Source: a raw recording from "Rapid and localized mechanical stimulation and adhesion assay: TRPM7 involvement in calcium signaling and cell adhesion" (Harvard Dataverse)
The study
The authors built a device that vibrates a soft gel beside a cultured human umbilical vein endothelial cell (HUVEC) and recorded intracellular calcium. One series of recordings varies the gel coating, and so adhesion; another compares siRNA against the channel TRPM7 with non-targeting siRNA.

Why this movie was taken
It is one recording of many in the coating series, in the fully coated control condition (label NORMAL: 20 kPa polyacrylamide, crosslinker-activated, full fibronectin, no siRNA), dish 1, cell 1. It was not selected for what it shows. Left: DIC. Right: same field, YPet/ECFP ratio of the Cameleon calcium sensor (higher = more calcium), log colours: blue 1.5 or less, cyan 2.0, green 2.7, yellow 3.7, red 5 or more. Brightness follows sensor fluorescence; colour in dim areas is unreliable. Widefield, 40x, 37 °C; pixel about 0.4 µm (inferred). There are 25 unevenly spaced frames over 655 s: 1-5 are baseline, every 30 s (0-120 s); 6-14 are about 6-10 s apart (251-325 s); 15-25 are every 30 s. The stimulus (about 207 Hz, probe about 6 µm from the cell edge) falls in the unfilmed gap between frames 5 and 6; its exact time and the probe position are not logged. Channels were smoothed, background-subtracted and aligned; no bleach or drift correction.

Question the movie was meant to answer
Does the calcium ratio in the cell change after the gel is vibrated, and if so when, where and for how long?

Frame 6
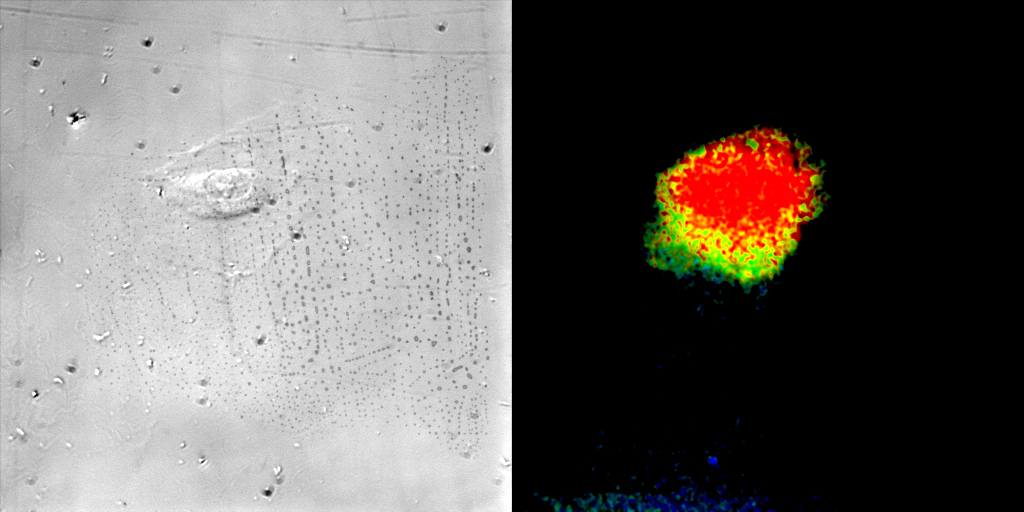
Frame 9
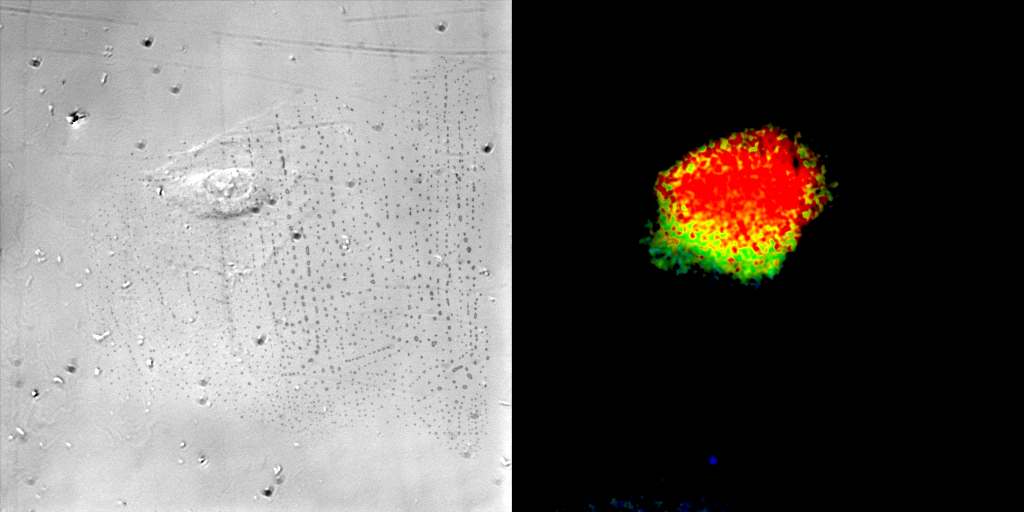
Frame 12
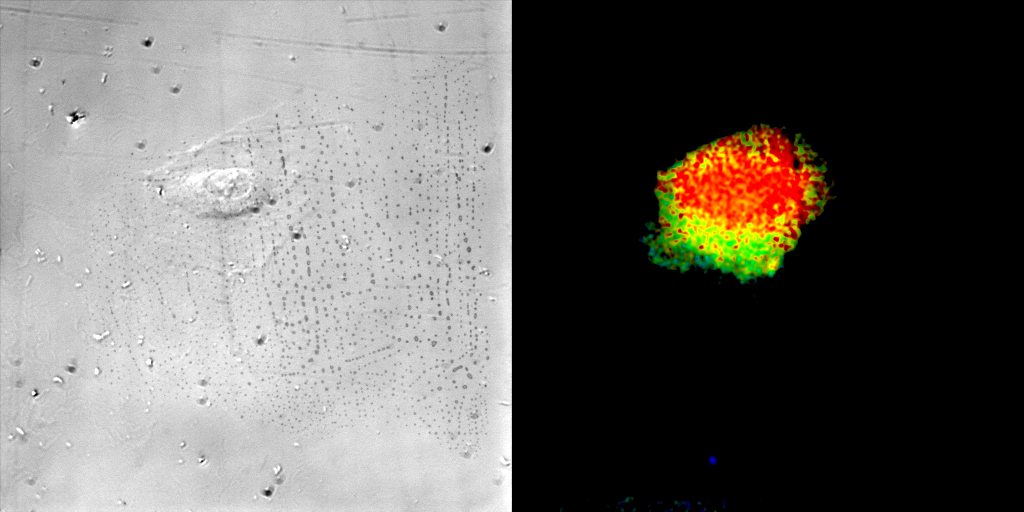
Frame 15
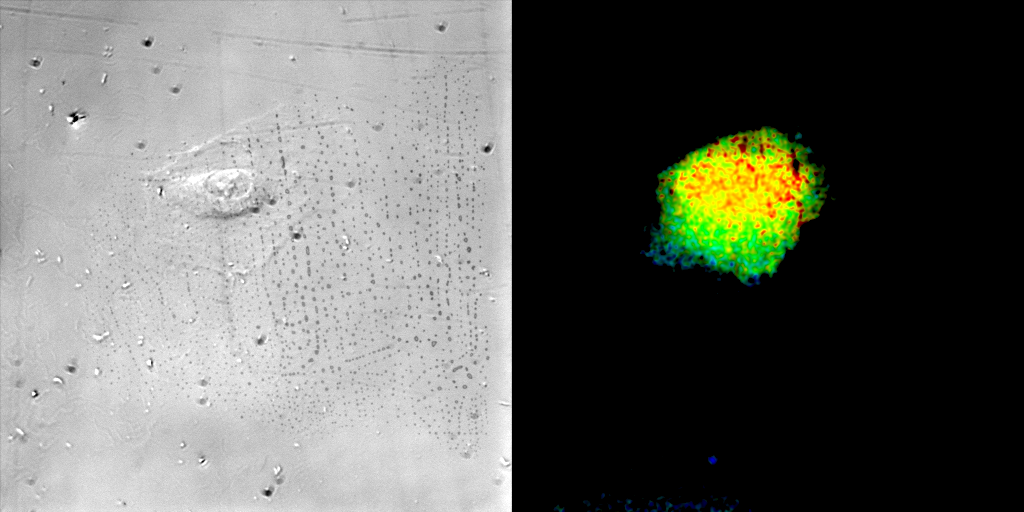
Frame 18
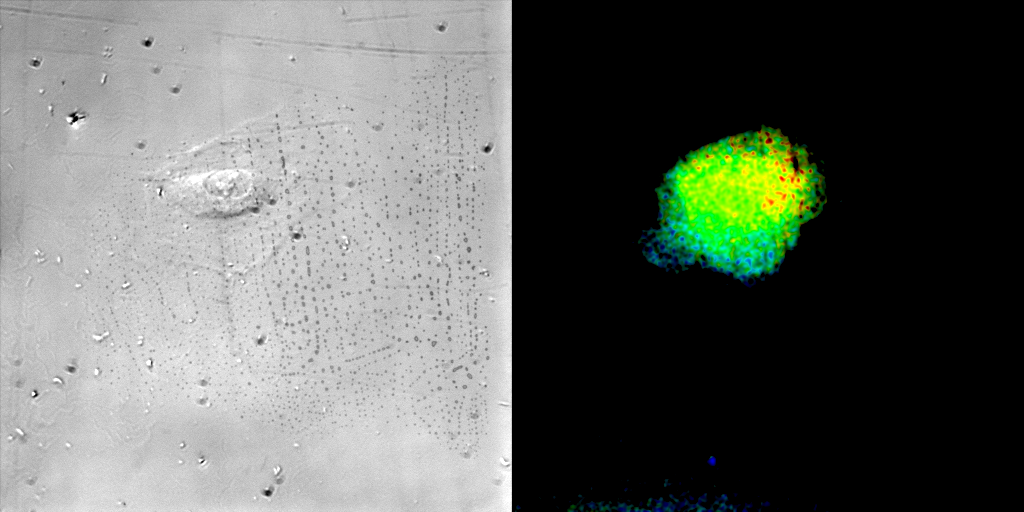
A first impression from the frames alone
One long, cell-wide calcium elevation that decays smoothly without oscillating. Seen: the ratio is at or above the scale limit in most of the body after the gap, then falls in nearly every frame to slightly above baseline at 655 s, with no second spike or wave. The notes put the half-time of the excess at about two minutes between 355 and 535 s (schedule), and three other fully coated cells finished their filmed rises within about a minute. Known: IP3-driven endothelial signals often oscillate, whereas store-operated entry or slow clearance gives a smooth tail. Inference: this cell may have emptied its ER in one large release and then held calcium up by store-operated entry. Alternatives are a brief, resealed membrane wound, or slow pumps.

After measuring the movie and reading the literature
One vessel cell's calcium took minutes to settle
After a brief vibration of the gel beside it, 1 of 6 human vessel-lining cells filled with calcium throughout and was still slightly raised more than six minutes later, while the other five, which filled only partly, settled within about half a minute; the movie cannot say why.

The tests that would name a mechanism (external calcium removal, channel blockers, ER depletion, an impermeant dye) cannot be run on this movie, so only the course of the signal is established, in 1 of 6 cells.

Endothelial cells answer a mechanical jolt with a calcium rise, usually strongest beside the probe. In this cell, calcium was raised throughout when filming resumed and was still slightly raised at 655 s. The whole-cell ratio went from 2.25 to 4.38 and ended at 2.55. The core was at the display cap until about 305 s, so its peak is unknown. Bands nearly free of capping had half-times of 92-95 s; regions fitted after capping ended gave 115-118 s. No re-rise exceeded baseline noise in the fitted core regions. The fall is not perfectly smooth: segment half-times scatter from 83 to 170 s, and every region drops abruptly between 305 and 315 s.

Five other cells, three fully coated, lost half of their excess in 5-17 s and all but 15% in 20-35 s in their hottest parts. Colour clipping, smoothing and background subtraction could distort the shape but not make the contrast: C4 reached similar ratios in a third of its area and its pixels dropped below 2.9 in a median of 20 s, against 268 s here, and stayed fast with comparable noise added. Drift and repeated frames are excluded. Because the stimulus is unfilmed and its time unlogged, other cells may have been caught later in their responses.

The first reader proposed an emptied ER followed by store-operated entry. The laboratory's earlier study makes that plausible, since global responses there needed external calcium and ER stores. But a Piezo1-TRPV4 sequence, a resealed wound or slow removal are all open. One result counts against a special mode: over the 6 cells, those flooded more widely recovered more slowly (Spearman 0.89; 0.80 without this cell, not significant). No comparison cell was flooded completely; the next reached 53%. The cell was also small, dim and had a higher resting ratio, so poor health is possible.

The nearest opened paper, PMC7948745, already shows transient and sustained force-evoked calcium in HUVEC. The source paper scores the maximum ratio near the probe; the passages read give no recovery time. What remains is the decay time of one cell-wide responder. Plotting recovery time against extent in all control recordings, from raw ratios, would decide whether it is an outlier or the end of a continuum.

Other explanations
1. Removal limited: a larger whole-cell load or weak pumps/mitochondria, about 35%. For: across 6 cells, the fraction of the cell responding ranked with whole-cell recovery time (Spearman 0.89, p=0.02; without this cell 0.80, p=0.10, n=5), so this may be the far end of a continuum. One exponential, no plateau in the core bands. The cell is small, dim and has a higher resting ratio (2.25 against 2.02-2.12), perhaps unhealthy. Against: C4, at 53% extent, recovered its whole-cell mean to 15% in 35 s; this cell took 308-398 s depending on mask.

2. Brief resealed wound or leak, about 20%. For: strain likened by the authors to injury work; ratio at the cap. Against: no abrupt sensor loss seen, though brightness is clipped; cell intact in DIC. HUVEC wounds reseal within about 30 s, so slow recovery would still need explaining.

3. Sensor saturation, display, lamp, noise or drift, about 5%. Against: in C4, 35% of the cell passed 3.8 and those pixels fell below 2.9 in a median of 20 s (95th percentile 20 s), against 268 s here (5th percentile 98 s); nearly uncapped bands are slow too. In favour of some distortion: with assumed Rmax 5.5-8 the calcium-proxy half-time is 53-89 s against 87 s for the ratio, so the calcium itself may fall faster than the ratio.

4. Timing bias: stimulus time is unlogged; the gap was 131 s here and 83-92 s elsewhere. Other cells may have been caught late, so their full durations are underestimated. It does not explain the difference in fall rate at matched ratio.

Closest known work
Nearest: PMC7948745 (opened). HUVEC; shear of 12 dyne/cm2 for 1 min, or Yoda1, left calcium raised at 8 min, TRPV4-dependent; 5 s of it gave only a transient. Same: short and long calcium responses to force in HUVEC. Differs: flow, dye, sustained phase rather than a decay nearly to baseline.

PMC3203865 (opened): same lab, earlier horizontal probe; 80% global responses. Same: cell-wide rise after gel vibration. Differs: classed by extent; no decay time in the passages read, although the Fig 2 caption plots time courses.

PMC10161044 (opened): HUVEC laser wounds with calcium wave, resealed within about 30 s; differs: true wound.

PMC4422584 (opened): source. PMC4337650 (abstract) and PMC13197774 (abstract): ER calcium release by force in stem cells; slow clearance prolonging signals.

Left as new: only the decay time of one cell-wide responder to this vibration.

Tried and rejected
A whole-lower-quarter region gave half-times of 228-337 s against baseline, or 59-88 s with a free end level above baseline (2.45-2.52 against 1.94), with rising cap fraction. I set it aside because it includes dim, receding edge; this choice matters and is why geometric core bands were rerun. Cell-outline shrinkage was not used: the threshold follows sensor brightness. One script failed part-way, rerun. Literature searches gave no direct match for a decay time; they match titles and abstracts of open papers only. A folder for a movie I had not opened was visible and not used. My earlier statement that the fall returns to its own baseline was too strong and is narrowed here.

